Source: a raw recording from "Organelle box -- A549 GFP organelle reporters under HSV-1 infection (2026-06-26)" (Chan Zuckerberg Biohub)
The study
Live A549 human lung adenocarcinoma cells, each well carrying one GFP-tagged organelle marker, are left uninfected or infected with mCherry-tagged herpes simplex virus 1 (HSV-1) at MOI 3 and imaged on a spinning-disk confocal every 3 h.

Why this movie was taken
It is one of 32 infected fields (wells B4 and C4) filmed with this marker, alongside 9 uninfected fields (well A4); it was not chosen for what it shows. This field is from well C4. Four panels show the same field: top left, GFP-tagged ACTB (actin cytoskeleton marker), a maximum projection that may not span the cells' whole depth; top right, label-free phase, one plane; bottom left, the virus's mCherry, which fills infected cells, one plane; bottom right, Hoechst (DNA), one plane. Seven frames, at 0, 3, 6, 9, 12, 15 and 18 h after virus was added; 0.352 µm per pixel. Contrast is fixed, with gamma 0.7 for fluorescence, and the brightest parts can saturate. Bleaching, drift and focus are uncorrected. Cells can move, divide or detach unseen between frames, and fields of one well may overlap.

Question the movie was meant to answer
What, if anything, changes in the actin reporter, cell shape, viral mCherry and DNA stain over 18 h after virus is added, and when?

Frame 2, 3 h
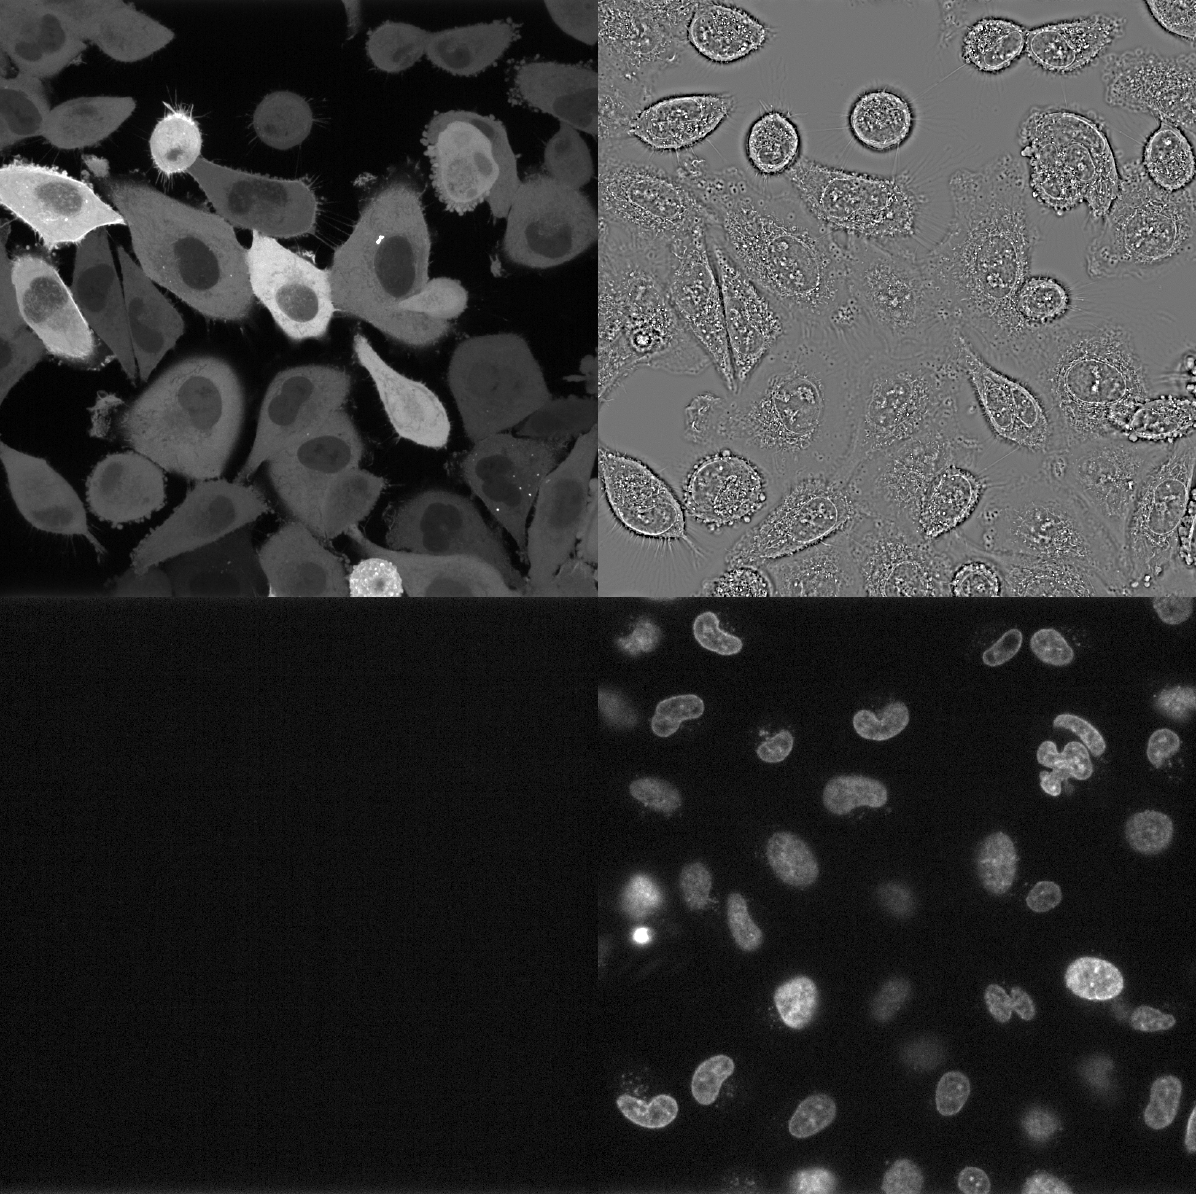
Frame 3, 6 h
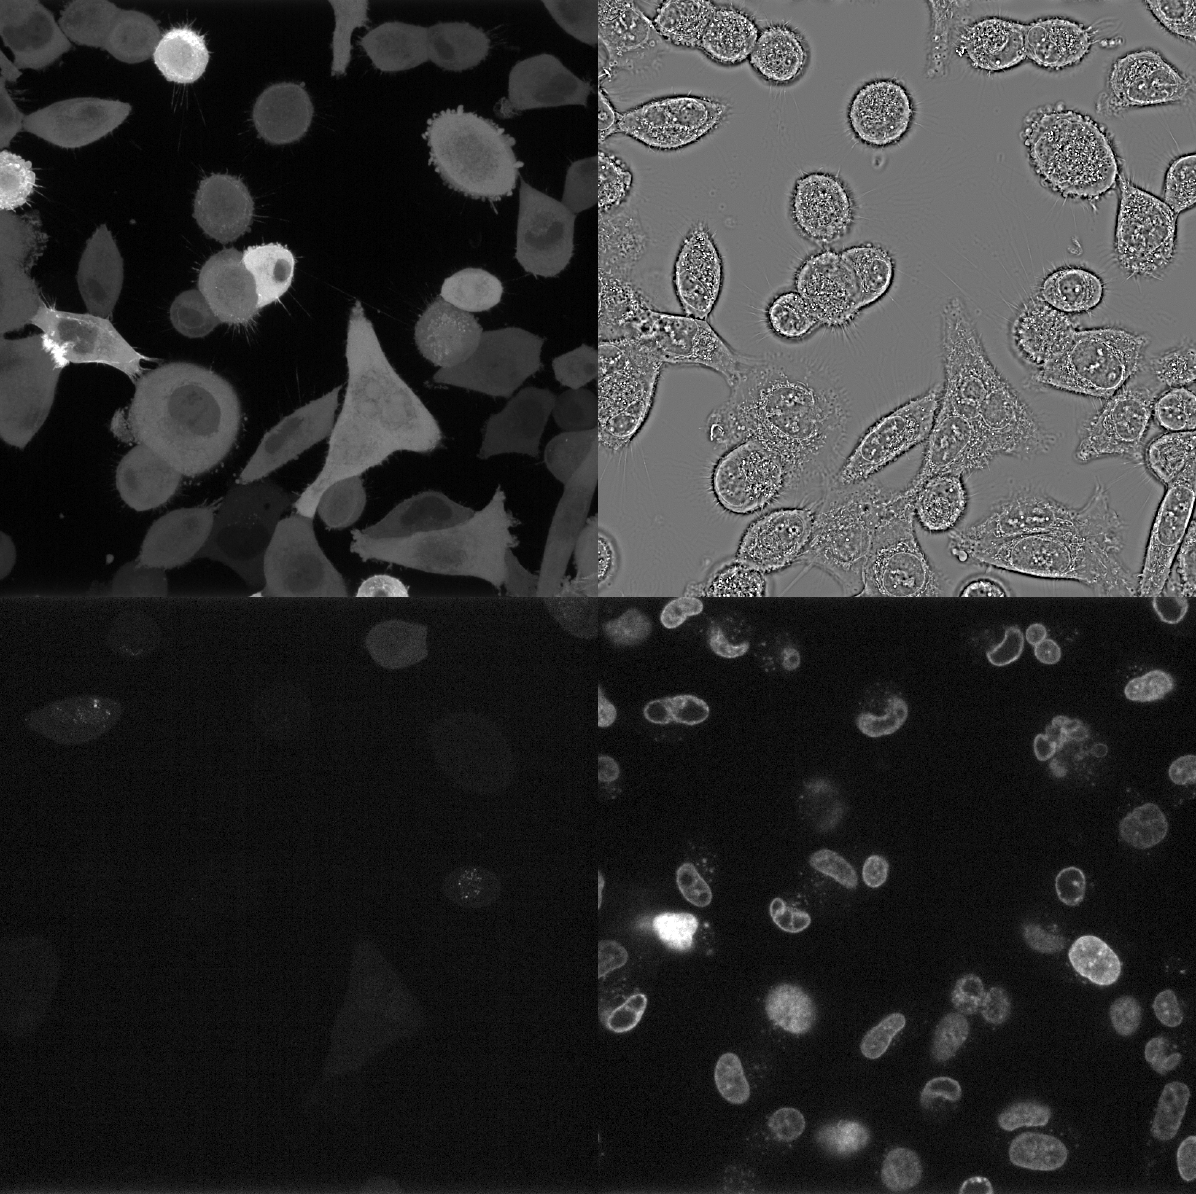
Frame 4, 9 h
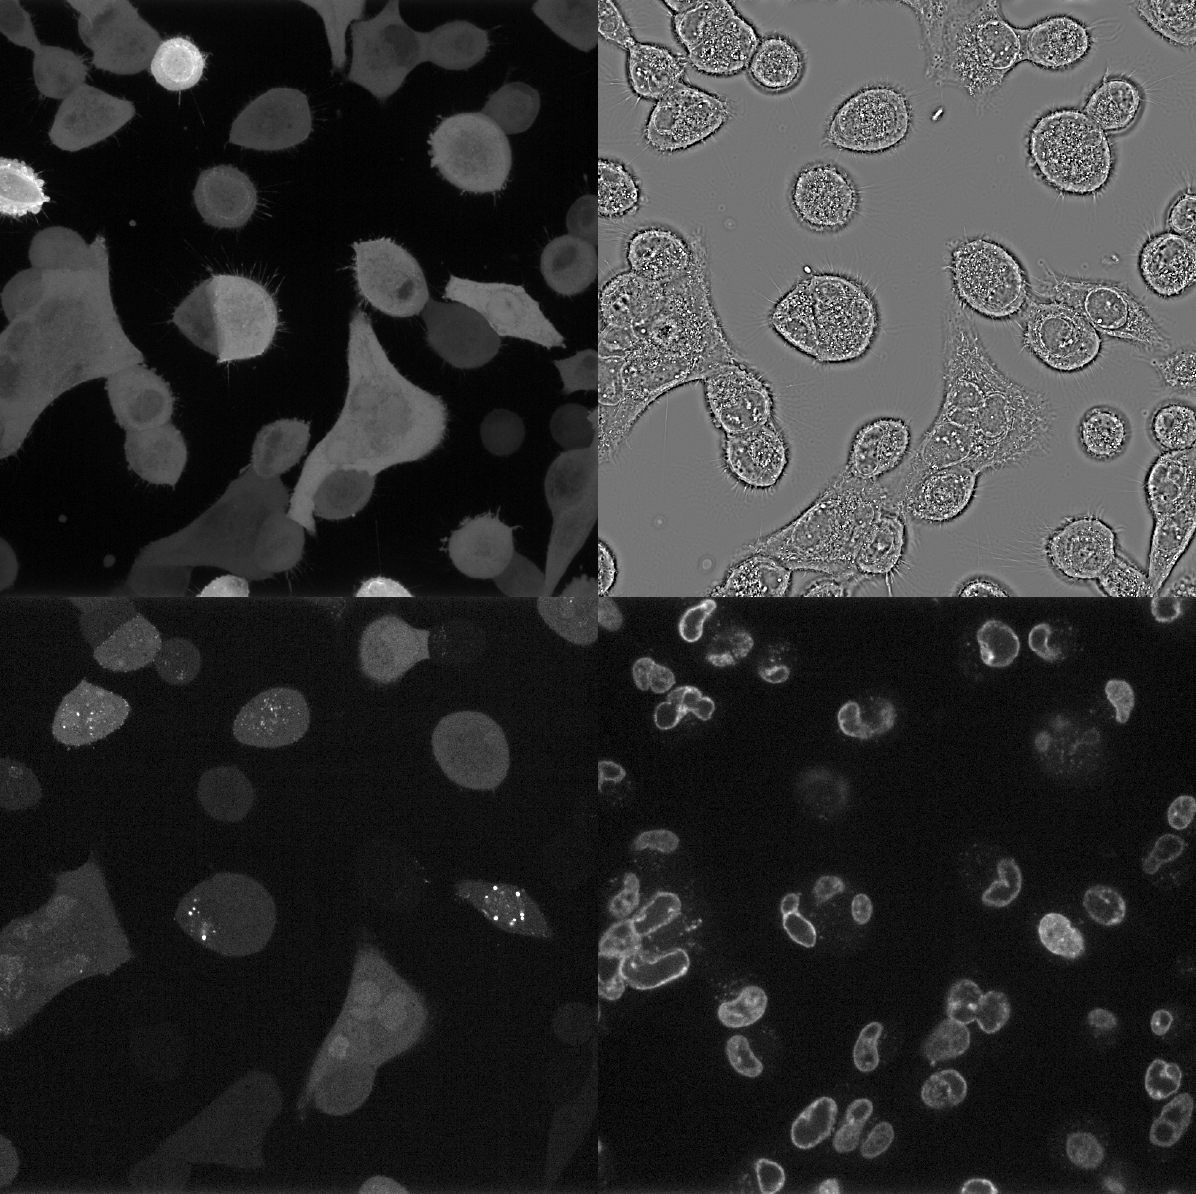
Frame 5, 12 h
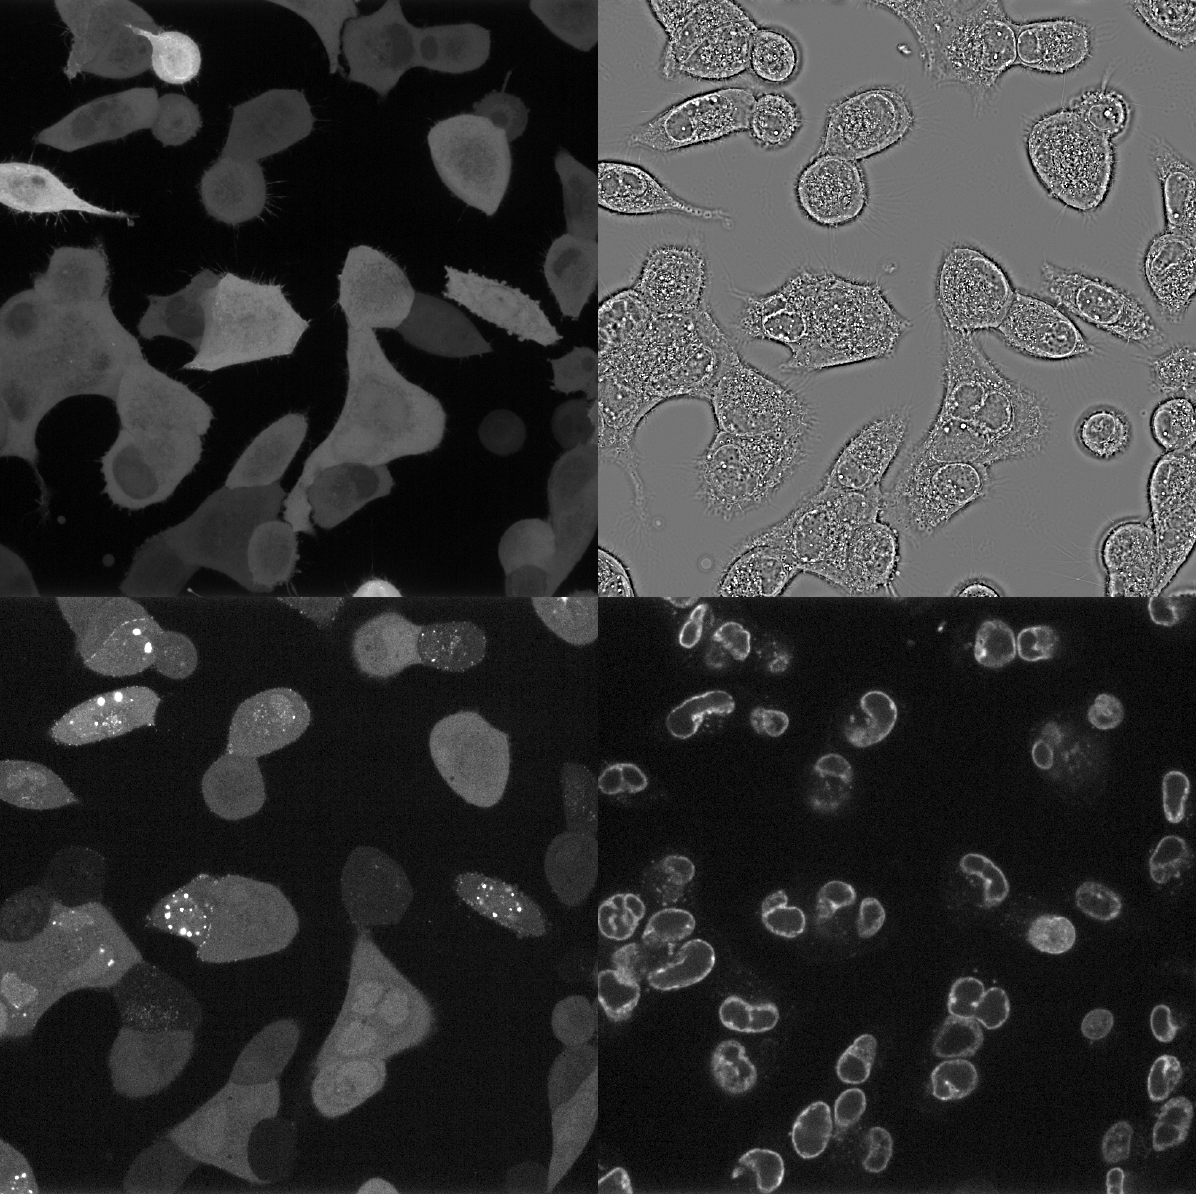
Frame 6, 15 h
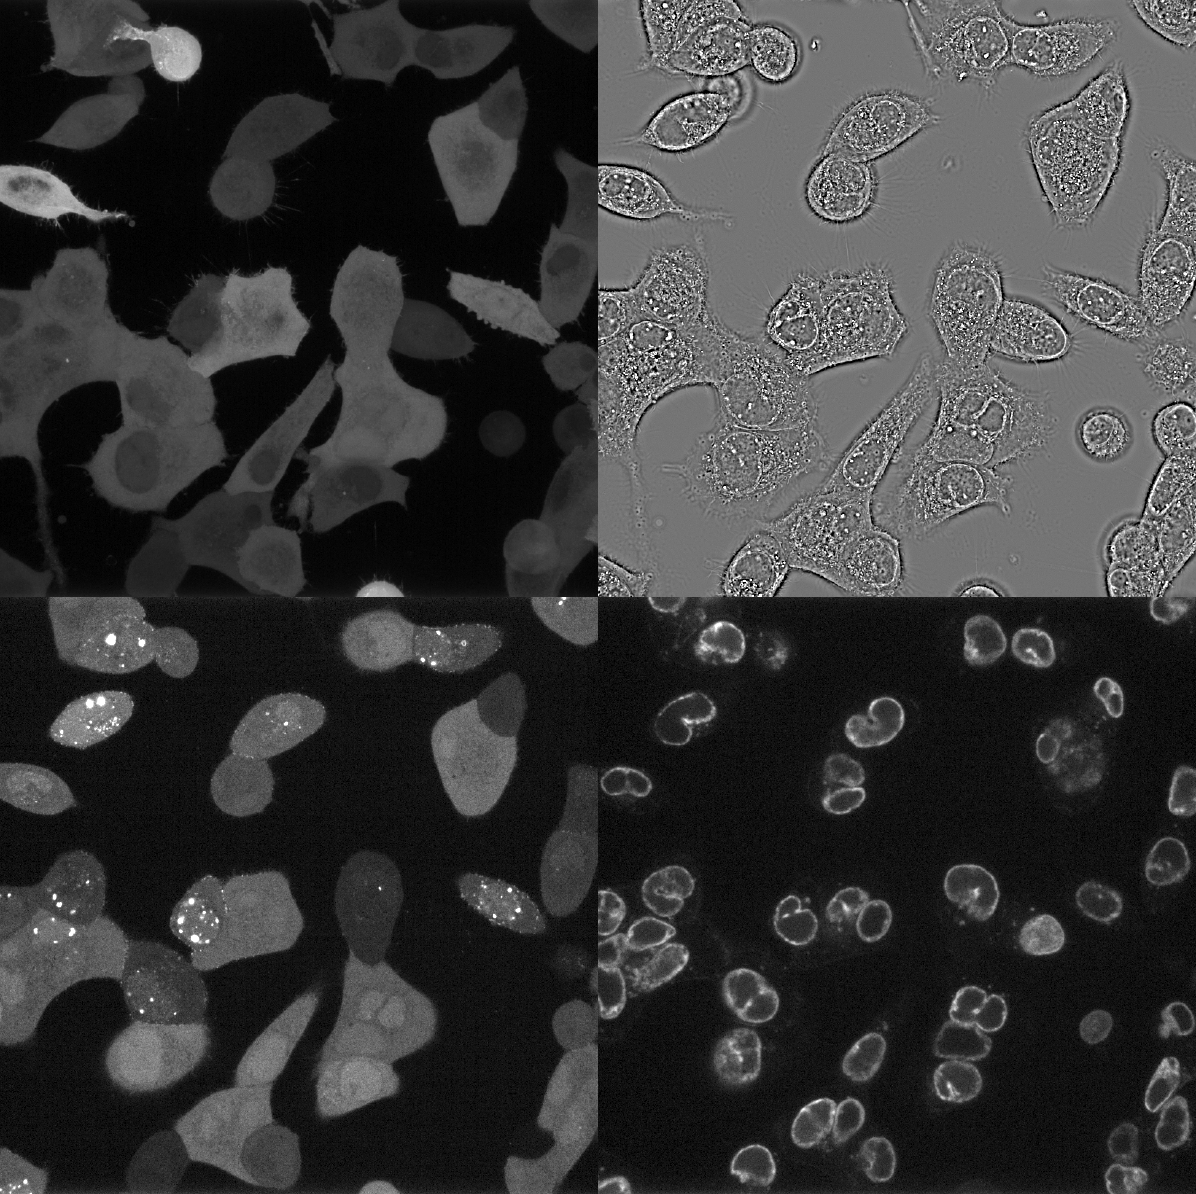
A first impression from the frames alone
Early rounding before detectable mCherry, then partial re-spreading while viral expression rises. Seen: many cells retract by 3 h with no detectable mCherry and round strongly by 6 h. Several then flatten between 9 and 15 h as their mCherry increases, including the central body and the left-cluster pair. A few round again by 18 h. Known: HSV-1 cytopathic rounding is usually treated as progressive. Inference: there may be two phases, an early contraction or loss of adhesion (entry signalling, immediate-early proteins or something in the inoculum) that the cell can reverse, and a later viral effect. Uninfected fields in the notes fill in over time, so imaging alone is a poor explanation.

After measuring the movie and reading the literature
Herpes-infected cells round early; a few flatten again
In all four infected fields checked, lung cells shrank and rounded before or as the virus's red marker first appeared; in the main field five of eight hand-picked cells later spread out again, but an unselected count across the four fields shows no general recovery.

Two things must come first. The cause of the early rounding cannot be tested here: no mock or inactivated inoculum is recorded. And an unselected test of re-spreading came out against a general recovery: of 12 edge-free cell groups in four infected fields, 4 grew more than 10% between 9 and 12 h, 5 shrank and 3 were flat.

The early phase is solid. In 4 of 4 infected fields, from two wells, cells lose covered area to a minimum at 9 h; in 0 of 2 uninfected fields do they, since those fill in. GFP and single-plane phase agree, so the projection, bleaching or threshold did not make it. In the main field, rounding is visible at 3 h while mCherry equals background; at 6 h it is already faintly present. Coverage is clearly reduced at 3 h only in the two C4 fields, not in B4.

The later phase is weaker than the first reader thought. In the main movie 5 of 8 hand-picked cells enlarge by at least 25% as mCherry rises. One grows from 382 um2 at 6 h to 613 at 15 h, then rounds to 431 at 18 h; 2 of the 5 re-round. The left-cluster pair grows from 872 to 1424 um2 between 9 and 12 h. But 3 of 8 do not enlarge, and elsewhere only 1 of 3 isolated cells does. Field coverage rises by 0.03-0.04 from 9 to 12 h in 4 of 4 fields, clearly beyond spatial sampling error in 1 of 4. The group test omits clusters at the edge, so it does not deny the left pair; it denies the general claim.

The central body carries a further confound. Two touching round cells of unequal GFP at 6 h become one body with two nuclei and even GFP and mCherry at 9 h, most simply a fusion. It then enlarges from 589 to 1020 um2, but one probable fusion is all I resolved, and multinucleate cells also occur uninfected.

So early rounding is seen; individual re-spreading is seen in a minority or a mixed share of cells; a coordinated second phase, its viral cause and adhesion recovery are untested or unsupported. Handling remains a rival for the first phase, though rounding that continues to 9 h speaks against it.

The nearest paper opened, PMC5215335, shows that viral pUL7-pUL51 stabilises focal adhesions and delays rounding in fixed cells. What is left as new is only that single infected A549 cells can reverse their rounding, seen here at three-hour steps in one experiment. HSV-1 rounding and fusion are themselves known kinds of event.

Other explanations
1. Two distinct phases, the first reader's reading: about 20%. For: 5 of 8 picked cells; minimum at 9 h then a rise in 4/4 fields. Against: unselected groups 4 up, 5 down of 12; 1 of 3 cells elsewhere; cells asynchronous (one of the left pair is spread at 6 h and round at 9 h); mCherry-positive tB stays round.
2. Inoculum, medium change or cooling causes the early contraction: about 20-25%, compatible with the best reading's shapes. For: early, and no mock procedure is recorded for A4. Against: it deepens to 6-9 h and at least one cell rounds only between 6 and 9 h.
3. Fusion accounts for flat late bodies: a contributor, about 10% as the whole cause. For: 1 well-resolved event. Other multinucleate bodies are suggestive only, since an uninfected cell is multinucleate too. Against: tA, TR2 and the left pair enlarge without visible merging.
4. Wrong identity: likely to matter at 0-6 h, under 5% for the stationary cells from 9 h (registered shifts at most 1 px per frame from 9 h).
5. Focus, bleaching, threshold or projection: under 5% for the early loss, since phase agrees. For the small 9>12 h rise about 15%: the group result shifts with threshold (0.97 vs 1.05).
6. Mitotic rounding: under 5%, field-wide and lasting hours.
7. Swelling of nuclei or cells: may add to projected area, not excluded as a contributor.

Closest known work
Nearest, PMC5215335 (opened): the HSV-1 pUL7-pUL51 complex localises to focal adhesions and keeps infected cells attached; deletion mutants round up faster than wild type. Same: rounding is opposed by viral proteins. Differs: fixed cells at 8 and 16 h; no round-then-spread sequence in the passages read. Left as new: only the observation that individual infected cells can enlarge again, and re-round, in live A549 cells.
PMC5962101 (opened): HSV-1 syncytia through syncytial mutations or salubrinal, fusion otherwise rare. Same: fusion of infected cells. Differs: Vero cells in the experiments read, no shape recovery.
PMC2882321 (passages around search words): ICP0 dismantles microtubules; a lead on cause only.
PMC10165398 (opening only): adhesion loss drives interphase rounding with retraction fibres; no virus.
PMC5676043 (opening only): tracked live HSV-1-infected cells; cell area not checked.

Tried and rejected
Against the reading: the unselected group test, 2 of 3 isolated cells elsewhere not re-spreading, 3 of 8 picked main-movie cells not re-spreading and 2 of 5 re-rounding, no clear coverage loss at 3 h in the B4 fields.
Methods discarded: counting isolated round objects, cells touch; automatic watershed in other movies, over-segmented; separate areas for the left pair from 9 h, replaced by a hand-cut pair area whose 15-18 h values include a little of a neighbour; nucleus counts as cell loss; the 6 h sampling boxes in a check for the bright and mid cells, misplaced, so levels come from a check.
Ten searches found no round-then-spread report for HSV-1, on titles and abstracts only.
Could the data handling have made it? The maximum projection may miss cell depth and the 0 h focus differs, but single-plane phase shows the early loss independently. Fixed display contrast with bleaching could hide dim thin edges late, which would work against re-spreading. Three-hour excerpting leaves identity before 6 h and brief shape cycles unresolved; the fields are unaveraged.

